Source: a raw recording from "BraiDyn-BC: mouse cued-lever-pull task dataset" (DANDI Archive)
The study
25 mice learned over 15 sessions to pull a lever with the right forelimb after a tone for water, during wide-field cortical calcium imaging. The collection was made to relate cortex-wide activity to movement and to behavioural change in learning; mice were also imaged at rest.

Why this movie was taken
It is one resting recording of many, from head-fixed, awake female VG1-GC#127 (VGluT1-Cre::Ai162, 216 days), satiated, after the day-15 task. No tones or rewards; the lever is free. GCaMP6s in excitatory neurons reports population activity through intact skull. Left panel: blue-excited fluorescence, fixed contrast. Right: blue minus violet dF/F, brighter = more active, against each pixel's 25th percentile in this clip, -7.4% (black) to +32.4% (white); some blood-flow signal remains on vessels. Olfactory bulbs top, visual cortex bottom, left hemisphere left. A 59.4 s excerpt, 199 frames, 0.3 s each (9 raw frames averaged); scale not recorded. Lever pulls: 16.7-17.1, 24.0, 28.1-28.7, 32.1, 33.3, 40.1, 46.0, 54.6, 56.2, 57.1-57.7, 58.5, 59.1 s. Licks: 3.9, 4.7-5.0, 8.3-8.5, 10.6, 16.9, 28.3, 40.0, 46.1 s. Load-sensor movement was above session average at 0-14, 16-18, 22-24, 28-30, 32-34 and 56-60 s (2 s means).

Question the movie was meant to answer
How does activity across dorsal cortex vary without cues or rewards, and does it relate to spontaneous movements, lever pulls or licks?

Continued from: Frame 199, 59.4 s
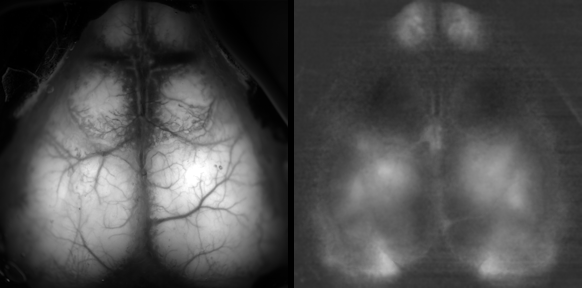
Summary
The dorsal cortex of this resting mouse moves between a few regional states of excitatory activity, often mirrored across the hemispheres, as expected from callosal and shared thalamic connections. During movement, medial somatosensory cortex (probably hindlimb and trunk) and barrel cortex led, often with visual cortex and the olfactory bulbs (0, 16-18, 22-23, 28-29, 32-34 and 56-59 s). Most of these activations collapsed within a second or two. After some of them the violet-excited reference implied by the two panels dropped by about 4-7% (18.6, 30.0 s), as a delayed blood-volume rise would do. It was not lowered over most cortex in the deep troughs at 42.9, 48.6 and 53.1 s, which therefore probably reflect reduced firing.

From about 34 to 56 s, with low body movement, the cortex did not go quiet. Frontal and lateral cortex surged on both sides within single 0.3 s steps at 36.0, 36.9, 38.4, 47.7, 50.7 and 53.4 s. Slight brain shifts accompanied the surges but explain only about 1% of their roughly 15-25% amplitude. Paired anterolateral frontal bands rose while somatosensory cortex was depressed (37.5, 44.1, 50.4 s). Visual cortex activated on both sides (39.9 s) or mainly on one (right 46.8-47.4, left 52.2 and 53.7 s). Renewed movement brought back a somatosensory-visual state, with frontal cortex low.

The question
The movie answers this partly. It clearly shows that activity varies strongly without cues or rewards: compare the somatosensory states at 0.0, 28.5 and 59.4 s with the frontal-lateral state at 36.9 s. Sustained body movement accompanies medial somatosensory activity most consistently, though the pattern also changed during continued movement (0-7.5 s). Lever pulls explain less: activity rose before several of them, and the pull at 24.0 s fell during a decline. Probable forelimb cortex was briefly stronger on the left after the 40.1, 46.0 and 54.6 s pulls, as a right-forelimb action predicts, but not after every pull. Licks preceded different patterns; the paired anterior lateral foci at 40.8 s might be mouth or face feedback. Overlapping actions, 2 s load averages and unmeasured whisking, facial movement and pupil size prevent causal conclusions.

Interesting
1. Abrupt, symmetric frontal-lateral surges recur without recorded actions. I am confident that they are calcium signals, unsure of their cause. A small unrecorded movement is plausible: in another resting mouse of this line, frontal jumps mostly coincide with lever pulls. Internally generated up-down alternation in quiet wakefulness (PMC5444901) is another candidate. So is abnormal synchrony: brief anterolateral events resembling interictal spikes occur in some other GCaMP6 lines (PMC5604087), although this line was not tested there. Face video with faster imaging and a field-potential electrode would separate these.

2. Left and right visual cortex sometimes activate separately (46.8-47.4, 52.2, 53.7 s), even while frontal areas act together (53.7 s). Eye-specific input or weak callosal coupling could explain it. I am fairly confident of the asymmetry, since no large brain shift or blood-flow change accompanies its peaks. Repeating the recording in darkness with both eyes tracked would separate visual input from internal activity.

3. The olfactory bulbs follow their own time course, outlasting cortical activation (29.4, 40.8-43.2 s) or rising before it (31.8 s), though at 24.6 s they fell with somatosensory cortex. Sniffing or arousal might drive them. I am fairly confident of the dissociation, but not of its cause. Simultaneous respiration recording and a GFP control mouse would test both.

